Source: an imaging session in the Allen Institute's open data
# Four somatostatin neurons in visual area AL, each with its own occasion to fire

Somatostatin (Sst) interneurons are often drawn as a single node in the cortical circuit: a pool that sums local excitation and returns it as inhibition. Four Sst cells recorded together in one mouse's anterolateral visual area (AL) did not behave like a pool. One answered every picture it was shown. One fired only after particular pictures had disappeared. One fired when the screen was blank and was silenced by pictures. The fourth was almost silent for seventy minutes and then responded vigorously to a film. I call them the broad cell, the offset cell, the gap cell and the film cell.

The broad and offset cells did fluctuate together, but only while the mouse sat still and its arousal came and went. Four cells cannot tell us how common each kind is. They do show how much an average over "the Sst population" can hide.

## The circuit and the experiment

From other work, many Sst cells inhibit the dendrites of pyramidal neurons. Their excitatory inputs strengthen during a burst, so they tend to be recruited late. They inhibit, and are inhibited by, interneurons containing vasoactive intestinal peptide (VIP). AL is a higher visual area that borders primary visual cortex and receives input from it.

These cells lay 287 µm deep, probably near the bottom of layer 2/3, in an adult male mouse. They expressed the calcium indicator GCaMP6f and were imaged about 11 times a second. Activity is given as brightening above rest (ΔF/F), or as calcium events, which probably reflect bursts of spikes and miss steady firing.

For an hour, natural images flashed for 250 ms, separated by 500 ms of grey. The mouse earned water by licking when the image changed. It knew the eight images from 33 earlier sessions, but this was the first session in which flashes were occasionally omitted (179 times). Five minutes of grey came before and after the task, and ten showings of a 30-second film ended the session.

The mouse supplied its own comparison of states. It ran until minute 30 of the recording, catching 52 of 78 changes before a four-minute lapse in licking. It then worked sitting still, catching 26 of 44. From minute 42 it rested and caught only one of 134. It ran again during the film.

## 1. Each cell has its own visual conditions

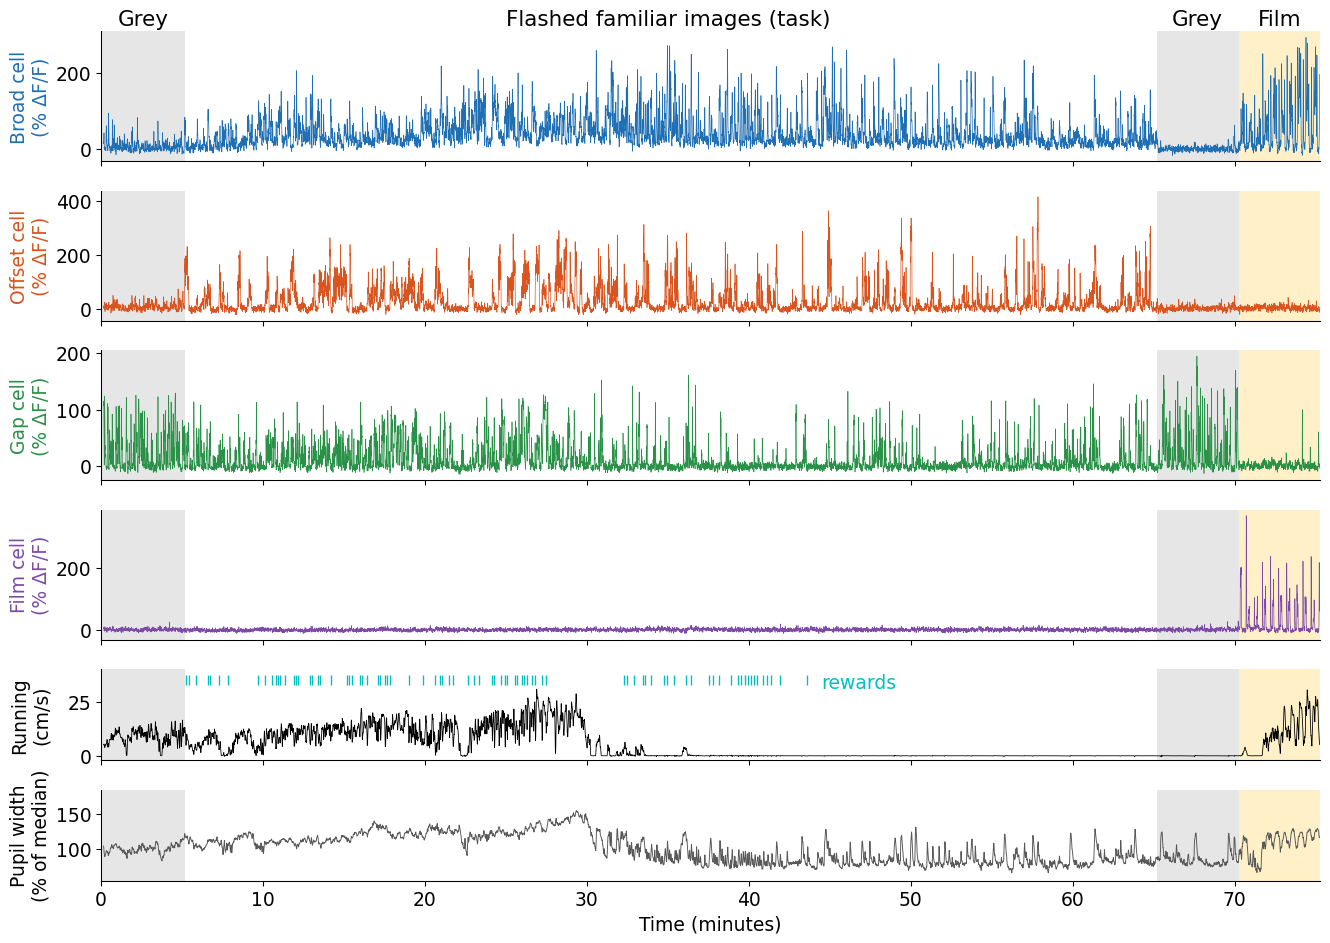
The broad cell produced 9 events a minute during the flashes and 41 during the film, although its average calcium differed far less (44 and 56% ΔF/F). The offset cell produced 12 a minute during the flashes and 0.4 during the film. Both were quiet on grey, giving 3 to 4 a minute at the start, when the mouse ran, and 0.4 at the end, when it sat still. The gap cell had the reverse preference: 23 a minute on grey, 11 during the flashes and about one during the film.

The film cell was the most extreme. It gave three detected events in the hour of the task and 114 in the five minutes of film, peaking at about 400% ΔF/F. It responded to two passages, together lasting about 7 of the 30 seconds, and its time course repeated closely between showings (correlation 0.86, whereas 99% of time-shifted controls fell below 0.11). The broad cell was also reliable (0.74), but mostly at other moments: the two cells' average film responses correlated at only 0.14.

The film cell had not simply drifted into focus, since its resting brightness changed by under 2% in the 25 minutes before the film. Nor was it waiting for the mouse to run, since it was silent through the earlier half hour of running.

The likeliest explanation is that these cells draw excitation from different sets of neurons. The film cell may need motion, or a feature that the eight pictures lacked. Either way, the task alone would have made a strongly visual neuron look unresponsive.

## 2. Three cells fire mostly after the image has gone

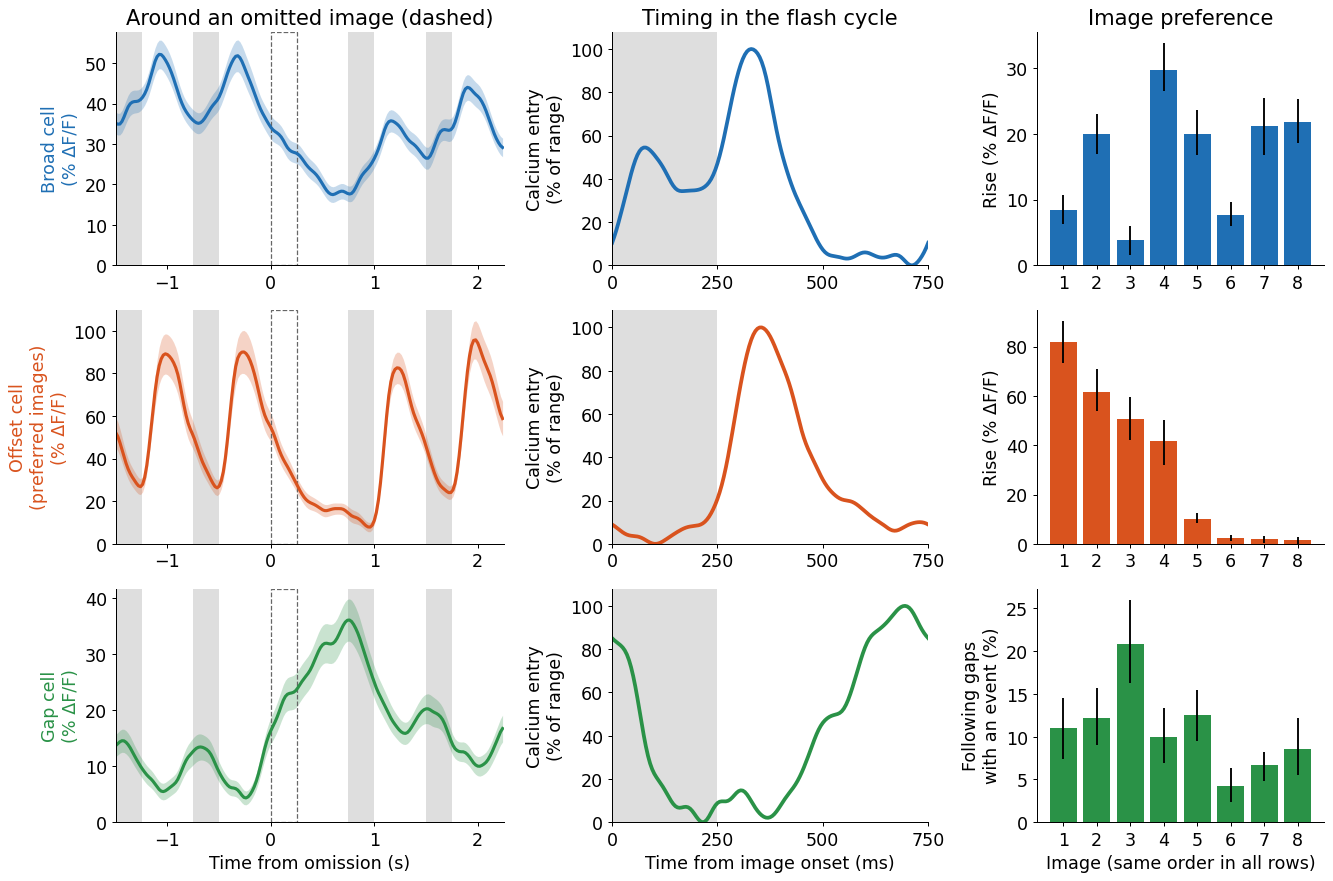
Each of the three active cells had its own timing within the 750 ms cycle (middle column, calcium entry estimated from brightening; grey bands mark images). The median event came 358 ms after image onset in the broad cell, 429 ms in the offset cell and 709 ms in the gap cell. All three were locked to the cycle far more tightly than in any of 1,000 shuffles. This order is an average, since only 13 of 4,623 flashes drew an event from all three. Event times trail the underlying spikes somewhat, but a clock error does not explain the lateness: the surrounding tissue began to brighten within about 50 to 75 ms of image onset.

The broad cell responded twice. Its calcium entry peaked about 80 ms after the image appeared and again, nearly twice as strongly, about 80 ms after it vanished. This second wave largely overlapped the offset cell's response. Every image raised the broad cell's activity, by about 4 to 30% ΔF/F.

The offset cell had only the second wave. Just 3 of its 671 events in ordinary cycles fell while the image was on. Its calcium began climbing about 50 ms after the image vanished, and 90% of its events fell between 357 and 523 ms after onset. The median shifted by just 6 ms across running, working while still, and resting.

It was also selective. Four images evoked rises of 42 to 82% ΔF/F and accounted for 98% of its events, while the other four evoked 2 to 11%. The ranking was nearly identical in separate halves of the data (correlation 0.97). Its response to the preferred images fell once and then held: 80% ΔF/F on the first flash after a change, 56% on the next three, and still 57% after twenty or more. When a flash was omitted the cell did not respond, so it needed a real image and was not just keeping the rhythm.

Slowly strengthening synapses alone would not readily produce two separate waves, or so abrupt a start. Both cells more probably receive input from neurons that respond to the removal of a pattern, or rebound from inhibition. That would also fit the offset cell's silence during a continuous film. With only one flash duration, a long fixed delay from onset remains possible. In either case, the offset cell's targets would be inhibited in a picture-specific way once the picture had gone.

## 3. The gap cell fills omissions, probably because nothing silences it

Between 100 and 550 ms after the onset of a repeated image, the gap cell produced only 0.5 events a minute. It recovered late in the grey interval, reaching 33 a minute in the last 100 ms before the next flash. If that flash was omitted, it carried on at 46 a minute (95% interval 36 to 56) until an image returned. Its calcium reached 33% ΔF/F, against 9% at the same point in an ordinary cycle.

The rising calcium trace in the figure (bottom left) looks like growing surprise, but most of the evidence favours a simpler reading. The event rate was nearly level through the omission, at 43, 43 and 51 a minute in successive thirds, and calcium accumulates under steady firing. There was no distinct burst when the image was due. The cell was also active on prolonged grey, when no flash was imminent. And although omissions were new to this mouse, the response showed no reliable trend across them.

One result does not fit pure release from suppression: the omission rate was twice the rate on prolonged grey. Rebound, or extra drive during the task, may contribute. Recovery also depended on the picture just seen, with events in 4 to 21% of the gaps that followed (bottom right). As a detector of omissions the cell would be poor, since only 37% of them drew an event.

Suppression by familiar images and ramping during omissions are the known signature of VIP cells in this task (Garrett et al., 2020, PMC7043888). Here the pattern appears in a cell labelled as Sst. Electrical recordings in the same kind of task likewise found that visual cortical firing ramps smoothly through an omission (Nitzan and Buzsáki, 2025, PMC12094227).

My guess is that the gap cell receives steady excitation and strong image-driven inhibition. Its identity is not certain, however. This mouse line also labels some fast-spiking parvalbumin cells, about 6 to 10% of labelled neurons in most cortical areas and layers, though only 2 to 3% in layer 2/3 of primary visual cortex (Hu et al., 2013, PMC3857604).

## 4. Running changes each cell differently

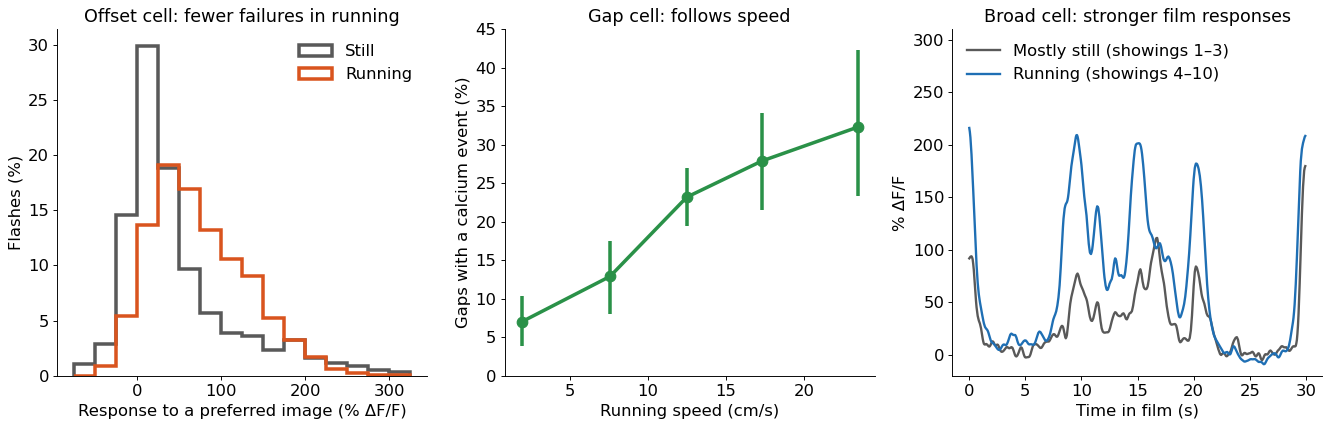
The offset cell was more dependable during running, but its ceiling was no higher. A preferred image evoked a rise above 50% ΔF/F on 61% of flashes during running and 33% during stillness. The largest responses were alike, with 95th percentiles of 184 and 194% ΔF/F. Although the states came in long blocks, reliability fell abruptly when the mouse stopped (78 to 33% between adjacent five-minute stretches). Speed hardly mattered once the mouse was moving, and nor did doing the task. The cell responded on 61% of flashes during the lapse when the mouse ran without licking, and on 34% and 32% when it sat still with and without licking.

The gap cell followed speed from moment to moment. Within the running period, and with licking excluded, it fired in 7% of gaps at speeds below 5 cm/s and 32% above 20 cm/s. The relation survived allowance for pupil size, eye position, brain displacement and elapsed time. Yet its average rate was the same on the opening grey screen, when the mouse ran, and the closing one, when it sat still (23.6 and 23.0 events a minute). Running may chiefly help this cell escape the suppression left by each image.

The broad cell's mean film response more than doubled when the mouse began to run, from 30 to 67% ΔF/F. But running came in the later showings, so repetition could contribute. The film cell changed little after a large first response (17% still, 21% running). During the task, the broad cell averaged the same in running and stillness (50 and 52%). That comparison is blurred by a slow, unexplained swell, from 20% early in the task to 75% near its middle and about 30% at its end.

In primary visual cortex, running is known to boost Sst cells during visual stimulation much more than in darkness (Pakan et al., 2016, PMC5030095; Dipoppa et al., 2018, PMC5946730). None of these AL cells shows the overall suppression that a simple chain from running to VIP cells to Sst cells would predict.

## 5. Brief arousals amplify visual drive

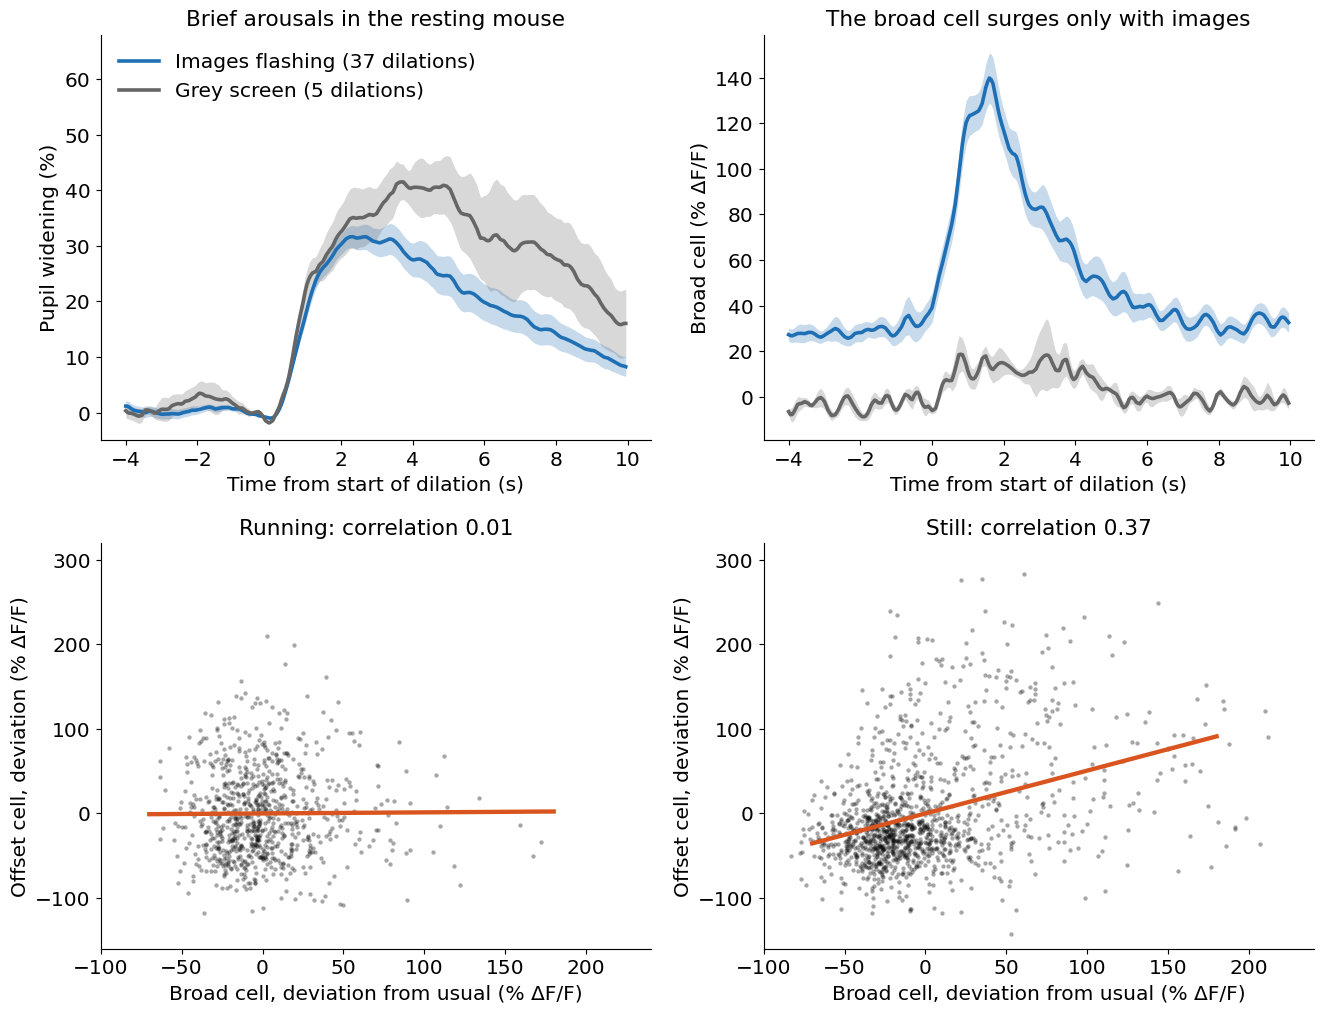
While the mouse rested in the last third of the task, its pupil widened in 37 distinct episodes, by 38% on average. The broad cell's activity rose in virtually every one, from a mean of 28 to 89% ΔF/F. This rise of 61 points was more than twice the largest obtained with shuffled episode times. The cell's activity ran about 0.8 seconds ahead of pupil size, as expected if both follow a common signal and the iris is slow.

Arousal alone did much less for this cell. Five dilations at least as large on average occurred on the grey screen just afterwards, and they raised it by only 12 points. Five is a small sample, but the contrast suggests that arousal acts mainly on visual input.

The offset cell tells the same story. On flashes accompanied by a widening pupil, its response to preferred images nearly tripled, from 35 to 102% ΔF/F. Its response to the other images went only from 2 to 10%. Because this happened late in the session, its weaker average response during stillness is unlikely to reflect a fading signal. The gap cell dipped slightly during the task's dilations, and by more than half during the few on grey. The film cell stayed silent.

Stray light from surrounding processes cannot account for the broad cell's surge, which was 14 times larger in the cell body than around it. The dilations often came with small fidgets and shifts of gaze. The surge was larger with these, but still exceeded 50 points in the half with the least wheel movement, and in the half with the least eye movement.

Rapid dilations are known to track noradrenaline-releasing axons in cortex, and the sustained dilation of running tracks acetylcholine-releasing axons (Reimer et al., 2016, PMC5105162). Either transmitter could bring the broad and offset cells closer to threshold or strengthen the excitatory cells that feed them. Neither was measured here.

## 6. Two cells fluctuate together only in the still mouse

The lower panels compare the broad and offset cells flash by flash on the offset cell's preferred images, after setting aside each cell's usual response. In the still mouse their fluctuations correlated at 0.37 (95% interval 0.30 to 0.44). In the running mouse the correlation was 0.01 (−0.07 to 0.09), although both cells were responding well.

Much of the coupling tracked arousal. Allowing for pupil size and its change cut the correlation to 0.16, whereas allowing for brain displacement left it at 0.36. The gap cell was nearly independent of both partners in either state, with correlations between −0.14 and 0.08.

What governed the broad cell changed accordingly. During running, image identity predicted 20% of its flash-to-flash variance in held-out stretches of the session, and the pupil added nothing. During stillness, image identity predicted only 3%, and adding the pupil raised this to 33%.

The probable reason is that running holds arousal high and steady, leaving each cell to follow its own inputs. At rest, arousal comes in pulses that lift both cells at once. Their correlation therefore need not imply any connection between them.

## 7. The cells follow the mouse's actions without clearly foretelling them

None of the three active cells reliably distinguished hits from misses in the moment before a change (78 changes while running, 43 while still). The test is weak, because about half the misses were merely late licks, within a second. Activity before a flash also failed to predict 131 licks at unchanged images, once the picture and time in the session were allowed for. The new omissions did mislead the mouse, which licked at 41% of the images that followed one, against 10% of ordinary repeats. But the gap cell was about equally active in omissions that did and did not lead to a lick (45 and 41% ΔF/F).

After a change, the cells did alter their activity. In the running mouse, the gap cell fired in 31% of gaps just before a change and only 2% just after. This looks like change detection, but the mouse was also braking, from 13 to 5 cm/s. Similarly hard braking without a change or a lick silenced the cell just as well (30% before, 2% after). In the resting mouse, changes did not suppress it at all (9% before, 15% after). The silence probably belongs largely to the animal's reaction.

The broad cell gave no extra response to the changed image during running. It did in the resting mouse, rising from 42 to 61% ΔF/F, and a smaller increase remained when the pupil did not dilate. Its clearest link to outcome came two to four seconds later, when it was about twice as active after hits as after misses (75 against 38% ΔF/F while running, 105 against 48% while still). This need not be a reward signal, because eight longer bouts of unrewarded licking in the still mouse raised it just as much. Drinking, movement and arousal cannot be separated here.

## What this suggests about inhibition in AL

In this one patch of cortex, the screen largely decided which Sst cell could fire and when, and the animal's state decided how often it did. Molecularly defined Sst subtypes are known to differ in how brain state affects them (Bugeon et al., 2022, PMC9279161), so these four may belong to different subtypes. They could equally be similar cells with different inputs. Several other labelled cells yielded no traces, so the four are not a census; one of those touches the offset cell and could contribute to its signal.

If their calcium reflects their output, the source of inhibition shifts through the flash cycle: the broad cell as an image appears, the broad and offset cells as it vanishes, and the gap cell as the grey wears on. Whether these cells inhibit the same pyramidal neurons, or each has its own targets, is something this recording cannot show.

